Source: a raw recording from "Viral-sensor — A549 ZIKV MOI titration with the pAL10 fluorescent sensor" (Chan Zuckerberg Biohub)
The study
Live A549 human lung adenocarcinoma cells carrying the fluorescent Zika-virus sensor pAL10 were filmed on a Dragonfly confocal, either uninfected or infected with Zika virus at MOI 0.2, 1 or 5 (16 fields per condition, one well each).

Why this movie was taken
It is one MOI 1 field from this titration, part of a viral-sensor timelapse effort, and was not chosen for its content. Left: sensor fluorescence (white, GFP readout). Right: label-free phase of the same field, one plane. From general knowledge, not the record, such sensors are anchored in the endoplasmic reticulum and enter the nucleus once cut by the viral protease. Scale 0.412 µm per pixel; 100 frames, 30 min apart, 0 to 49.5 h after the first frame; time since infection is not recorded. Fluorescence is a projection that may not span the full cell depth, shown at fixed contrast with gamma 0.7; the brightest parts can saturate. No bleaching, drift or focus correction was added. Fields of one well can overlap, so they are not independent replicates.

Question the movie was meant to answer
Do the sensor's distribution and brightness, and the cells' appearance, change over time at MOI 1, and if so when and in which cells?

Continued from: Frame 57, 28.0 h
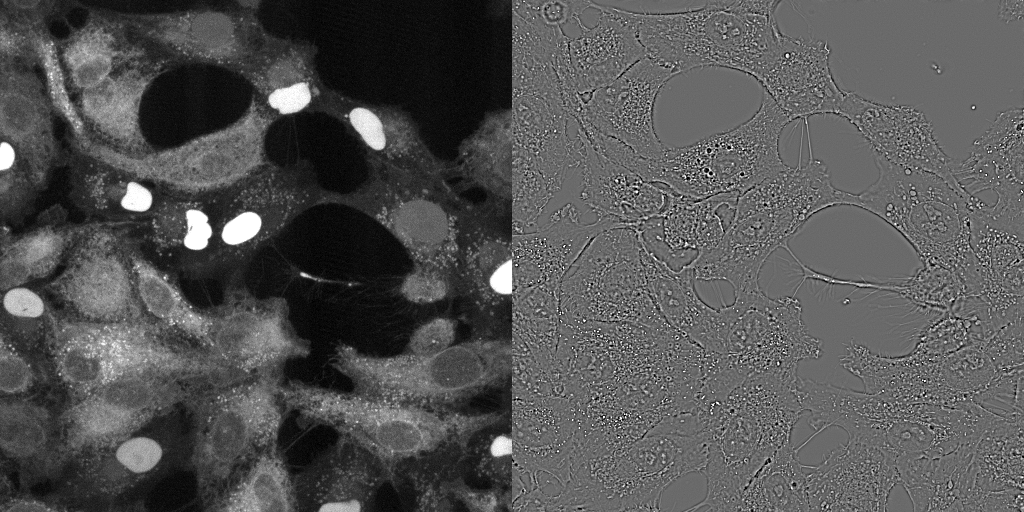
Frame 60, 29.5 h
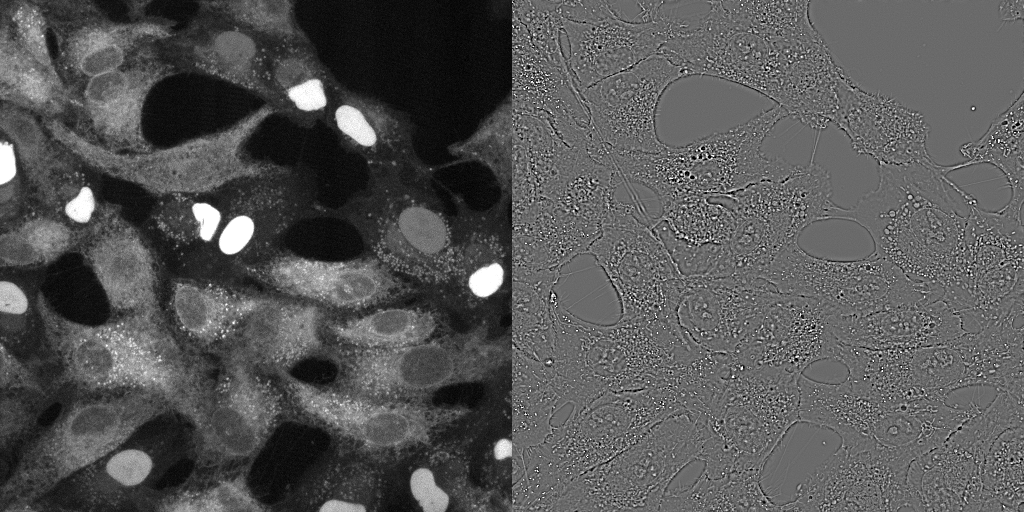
The unconverted division finishes cleanly, and its daughters restore the sheet. They are small and compact at 28 h, but by 28.5 h both have spread. The upper one runs a broad lamella along the track of the retraction fibres and bright strand, closing much of the gap by 29.5 h. Both keep outlined nuclei darker than their sensor-rich cytoplasm. A few bright spots inside the upper daughter's nucleus from 29 h may be ER folds or trapped membrane; they do not resemble the even filling that marks protease activity.

Conversion does not stop migration: the upper daughter of the first converted division moves steadily toward the left-hand group, its nucleus compact and bright, so having divided while converted has not stopped it either. Its sister's lobed nucleus still cups the dim, puncta-ringed mass and retains freed sensor. The responder confirmed at 28 h stays evenly filled within a ring of puncta. The upper-edge candidate is filling too: its nucleus brightens while its cytoplasm fades, and by 29.5 h it stands out.

A converted, bilobed nucleus enters at the lower edge by 29 h; its onset was not seen. No converted cell visibly dies.

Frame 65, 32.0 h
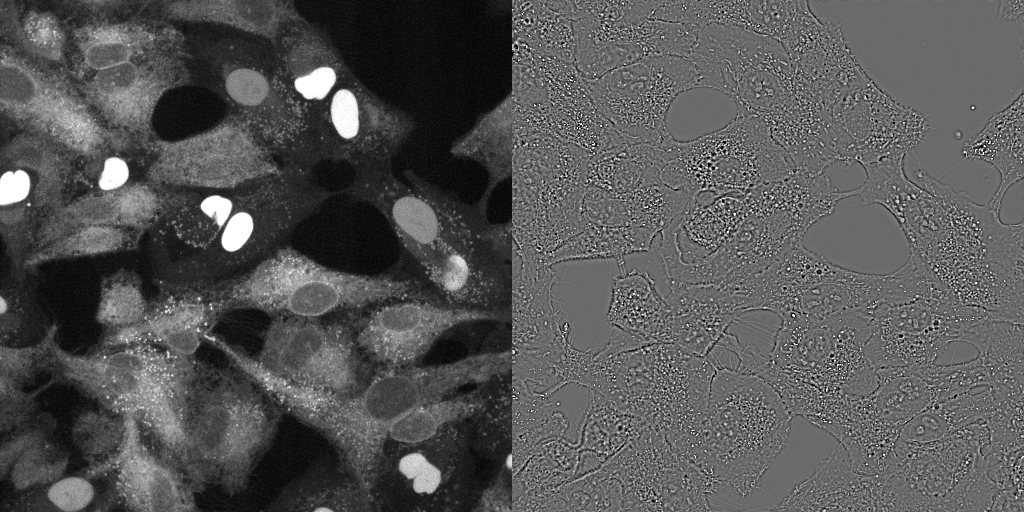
Viral protease activity is now clear in the upper-edge cell, while unconverted cells keep dividing. The upper-edge nucleus brightens steadily from 30 to 32 h as its cytoplasm fades to puncta, reaching more than twice the brightness of its surroundings by 31 h. A cell beside the left gap is narrowing at 30 h but still shows a darker nuclear region; by 30.5 h cytokinesis has pinched it into a dumbbell among retraction fibres, and by 31 h the daughters have parted. The upper one spreads along the left-hand group by 32 h, while the lower stays compact on the gap margin. Neither has a bright, filled nucleus. At the lower left, another unconverted cell contracts by 32 h into what look like two rounded bodies.

The lower daughter of the first converted division is retracting: in phase it becomes a rounded, coarse granular body beside a thin lamella, with its lobed nucleus pressed to one side, so the puncta-ringed mass is its own gathered cytoplasm. It still retains freed sensor, but this looks like early cytopathic stress. Its sister still migrates. At the right, a strongly converted nucleus dims on one side at 31 and 32 h but is bright at 31.5 h; this alternation suits tilting partly out of the imaged depth better than sensor loss.

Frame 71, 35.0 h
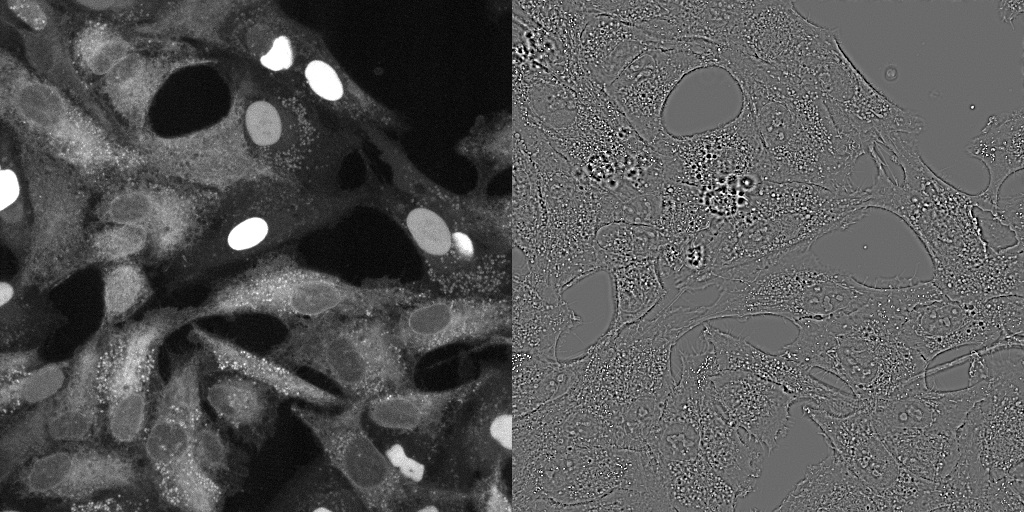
The first convincing deaths now strike converted cells, and both victims are daughters of the first converted division. The lower daughter still holds freed sensor at 32.5 h; by 33 h its nuclear signal and puncta are gone and a cluster of blebs occupies its site. The upper daughter, which had migrated to the left-hand group, dies at the same time: its nucleus breaks into bright bodies by 33 h, the cell blebs in phase by 33.5 h, and its fluorescence is gone by 34 h, through leakage or lifting out of the imaged depth. Fragmentation and blebbing point to apoptosis. Two sisters, now well apart, dying within about half an hour of each other, 11-12 h after their nuclei reformed and about 18 h after their mother's nucleus filled, suggests an inherited clock such as shared viral load or a shared mitotic defect. The first responder's oval nucleus next to the lower daughter stays intact, so conversion time alone does not set death. Another blebbing cell at the upper-left edge has unknown sensor status.

A new conversion starts at the lower left. An elongated punctate cell, descended from the heavily punctate cell that divided at 21.5-22 h, has an outlined nucleus at 33-34 h; it fills by 34.5 h and clearly outshines its cytoplasm by 35 h.

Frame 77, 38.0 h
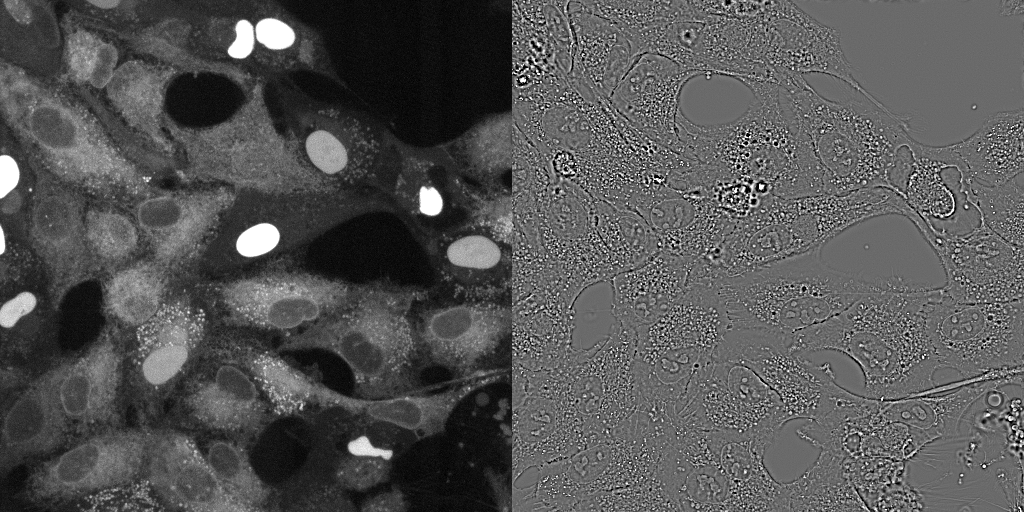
A second punctate cell joins the new wave of conversion while another infected cell dies. In the lower-left group, a sensor-rich cell has a nearly filled but still rimmed nucleus at 35-35.5 h; it stands out from 36 h and keeps brightening to 38 h as the perinuclear ER haze breaks into bright puncta, the sequence seen in the lower early responder. The punctate cell that filled at 34.5-35 h leaves past the left edge, still converted. Two onsets within about an hour, roughly 24 h after the first responder began to fill, could reflect second-round infection, although slow first-round replication remains possible.

At the lower right edge, a strongly converted cell begins to bleb at its margin by 37 h. At 37.5 h its nucleus is still bright but its cytoplasm has suddenly turned brighter, so freed sensor is leaking from the nucleus; by 38 h only dim rounded bodies remain beside blebs in phase. Leakage and loss within about an hour fit lytic or late apoptotic death.

The right-hand nucleus that dimmed on and off is bright from 35.5 h and stays compact as its cell moves past the oval responder nucleus, which supports tilt or overlap as the cause. However, its cell has contracted to a sharp-edged, coarse-textured body, so it may be stressed.

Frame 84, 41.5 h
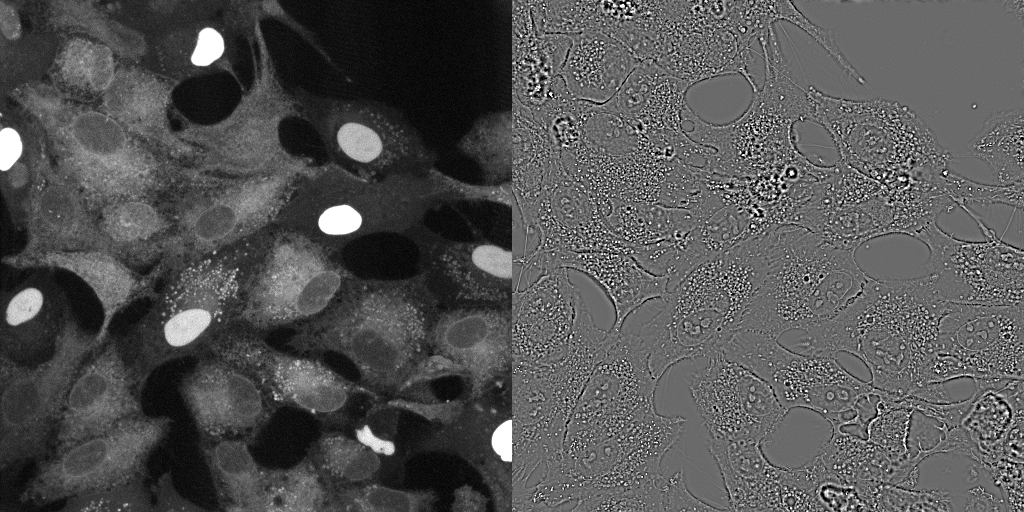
Another converted cell now almost certainly dies: the right-hand cell that has looked contracted and stressed since 38 h. Its nucleus becomes smaller and rounder between 38 and 40 h as the cell body contracts, yet still holds freed sensor at 40.5 h. By 41 h that signal is gone, leaving coarse, granular remains in phase. Slow condensation followed by loss within half an hour suggests late membrane failure, though debris may also have lifted out of the imaged depth.

In the lower-left cell of the new wave, the viral protease keeps working: its nucleus brightens further while the perinuclear haze gives way to scattered puncta. Conversion also permits long survival and movement: the first responder, converted since about 13 h and never seen to divide, advances and spreads along the central gap with a smooth, saturated nucleus. The left-edge converted cell flattens, its nucleus becoming larger and dimmer, perhaps as sensor is diluted. A converted cell with a large, strongly lobed nucleus and a rounded, coarse body enters at the lower right edge from about 40 h; its onset was not seen. A punctate elongated cell beside the central gap keeps an outlined nucleus, and no further onset is convincing.

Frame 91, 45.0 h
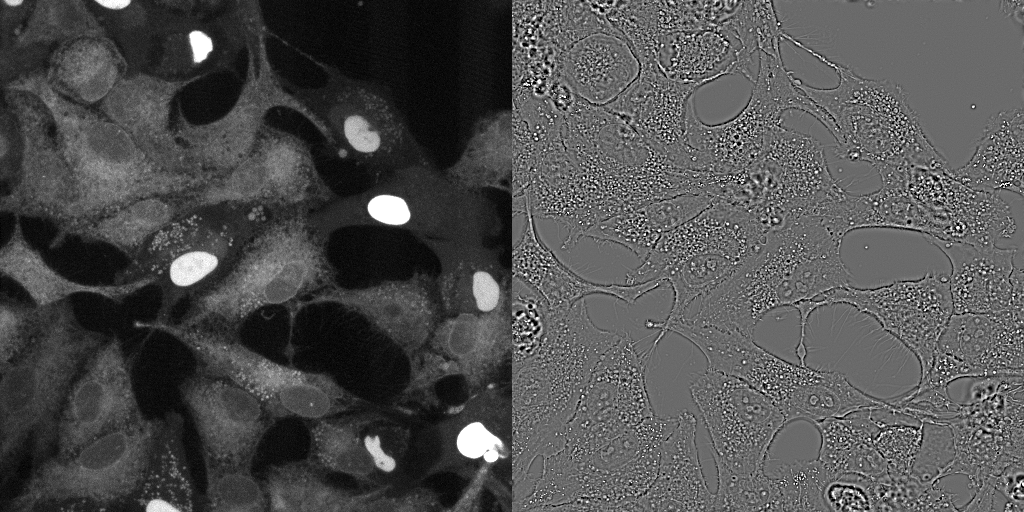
One infected cell divides while another dies, so the viral protease alone does not decide a cell's fate. The right-edge converted cell, the pointed cell's late-responding sister, still has a bright nucleus at 42 h, but by 42.5 h freed sensor fills its cytoplasm while retraction fibres form at its margin, consistent with mitotic envelope breakdown. A small nucleus reconcentrates sensor by 44 h and brightens by 45 h while the cell respreads. This matches the earlier converted divisions, although only one daughter is clearly in view.

The left-edge converted cell shows how death differs. Its nucleus shrinks and bends by 42.5 h; at 43 h only a dim remnant remains as freed sensor leaks evenly through the cytoplasm; and by 43.5 h the cell is a cluster of blebs. Condensation before leakage, then blebbing, suggests apoptosis, whereas the dividing nucleus emptied without shrinking.

Two other converted nuclei deform: one near the upper gap becomes kidney-shaped by 44 h, and the topmost, in a daughter of the pointed cell, narrows and indents as its cell edge sharpens. Both retain sensor. A rounded body beside the first lies out in the gap, so it is probably debris. Another converted, punctate cell moves in at the lower edge from 43.5 h. The central unconverted cell retracts, opening a gap crossed by a thin tether and retraction fibres; its punctate neighbour keeps an outlined nucleus.

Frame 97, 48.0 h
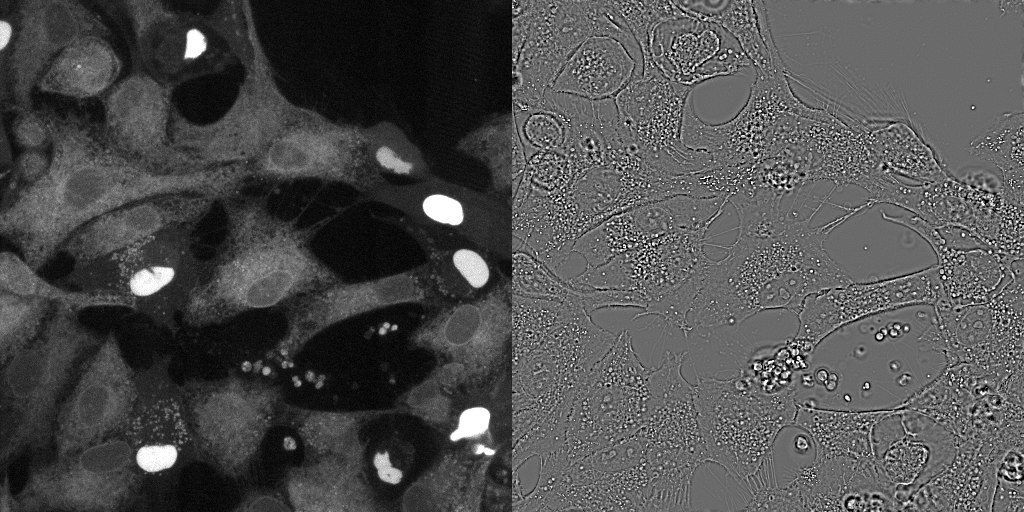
A cell with no clear sign of viral protease activity now dies, so sensor conversion does not mark every cell that is lost. The punctate elongated cell beside the central gap keeps a darker, outlined nucleus to 46 h, contracts into a rounded body by 46.5 h and blebs by 47 h. By 47.5-48 h it has broken into sensor-carrying vesicles and granular remains, which favours apoptosis over abrupt lysis. Bystander stress, background death or infection that the sensor missed could explain it.

The converted cell near the upper gap may be next: its nucleus was smooth and oval again by 46 h, but between 47.5 and 48 h it crumples as the cell retracts onto fibres. It still retains sensor, so early apoptosis is likelier than mitotic envelope breakdown, but unproven.

Unconverted cells still divide. The central cell that had retracted rounds at 45.5 h around an irregular dark centre. By 46 h a ball sits on a stalk above a second cell body, and by 47-47.5 h both have spread but remain joined by a thin, beaded bridge that looks like a midbody; the upper daughter stretches across the gap. A left-hand cell rounds at 47 h and probably divides into two by 47.5 h.

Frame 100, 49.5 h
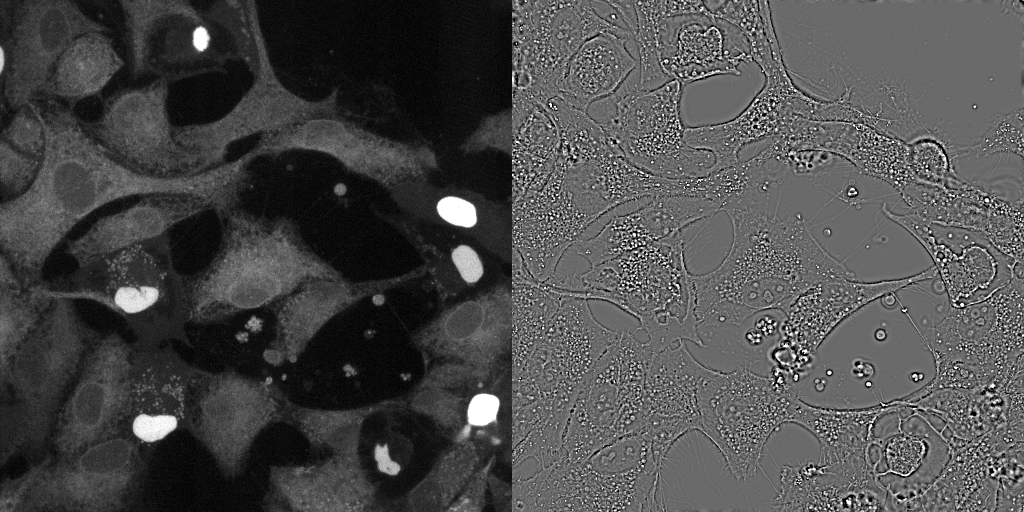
The converted cell near the upper gap has lost its nuclear compartment, and the movie ends before its fate is settled. Its crumpled nucleus still held freed sensor at 48 h. By 48.5 h that signal was spread evenly through a rounded body, so the nuclear envelope had opened. The body then shrank, and its signal had nearly gone by 49.5 h. Crumpling followed by fading favours death, but it stays smooth in phase without blebs, and earlier dividing responders also released sensor, so mitosis remains possible.

The topmost converted nucleus, in a daughter of the pointed cell, condenses to a small bright body, and coarse cytoplasm gathers inside a thin lamella; it is probably heading into apoptosis with its membrane still intact. The lower-right lobed responder stays contracted in the same way. In contrast, the first responder, converted since about 13 h, is still spread with a bright, intact nucleus, as are the two punctate responders at left, so long-lasting sensor conversion does not dictate one time of death.

Unconverted cells keep outlined nuclei. The left-hand pair flattens, supporting the division suspected at 47.5 h, while the upper daughter of the central division shortens toward its neighbour among the apoptotic vesicles. No new conversion is clear.

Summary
Zika's protease probably frees this sensor from the ER, letting its fluorescent part collect in nuclei. Until about 10.5 h cells divided, migrated and closed gaps with no convincing conversion; nuclei stayed outlined and darker than cytoplasm. One nucleus then filled from 11 h and clearly outshone its cytoplasm by 13 h, followed by two neighbours and a left-edge cell by 15 h and others by 18.5 h. Their ER haze faded, often leaving puncta. Later onsets came at 26-32 h and, in two punctate cells, at 34.5-36 h, perhaps through second-round infection. Converted cells could still move and divide: freed sensor flooded the cytoplasm when the nuclear envelope opened, then reconcentrated in daughter nuclei (19-22 h, 24.5-26.5 h, and one partly visible event at 42-45 h). Converted cells were lost from 33 h, beginning with both daughters of the first converted division, usually after nuclear condensation, fragmentation or leakage, leaving blebs or granular remains. The first responder survived to 49.5 h beside many unconverted cells, one of which died by 48 h.

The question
Largely answered for this field. Sensor distribution, nuclear brightness and cell appearance all change, asynchronously and in a minority of cells. Compare outlined nuclei at 0 h with three filled central nuclei at 17 h, their brighter descendants at 26.5 h, blebbing at 33.5 h, and condensed or lobed nuclei beside unconverted cells at 49.5 h. In two uninfected fields from another well no comparable bright nucleus appeared through 49.5 h, although cells divided and some carried puncta, so the filling goes with infection and puncta alone do not. Another field of this well also showed filled nuclei by 13 h, though fields may overlap. Conversion preceded most observed deaths, but not every one. Infection of individual cells is inferred, because there is no independent viral marker and infection time is unknown. Saturation hides late increases, cells enter and leave, and divisions multiply positive nuclei, so this field cannot give an infection rate or MOI effect.

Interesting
1. The first converted division (19-22 h) yielded two daughters that moved apart yet both died at about 33 h, while the first responder, converted earlier and undivided, lived on. The shared fate is well supported; whether virus load or a mitotic error sets it is a guess. Bright bodies beside one daughter nucleus may be inherited aggregates rather than micronuclei. Film labelled chromatin and a caspase reporter with lineage tracking in infected and mock cells.

2. Sister cells can differ: one daughter of the 0.5 h division converted by about 14 h, the other at about 26 h, and the late one divided at 42-45 h. The lineage is fairly certain; unequal inheritance or separate infection could explain the lag. Time infection precisely and track sisters with a viral-RNA reporter.

3. An unconverted, punctate cell fragmented at 46-48 h. Bystander stress, background death or undetected infection are possible; apoptosis is likely, its cause unknown. Combine a caspase reporter with endpoint viral-antigen staining, mock controls and protease inhibition.

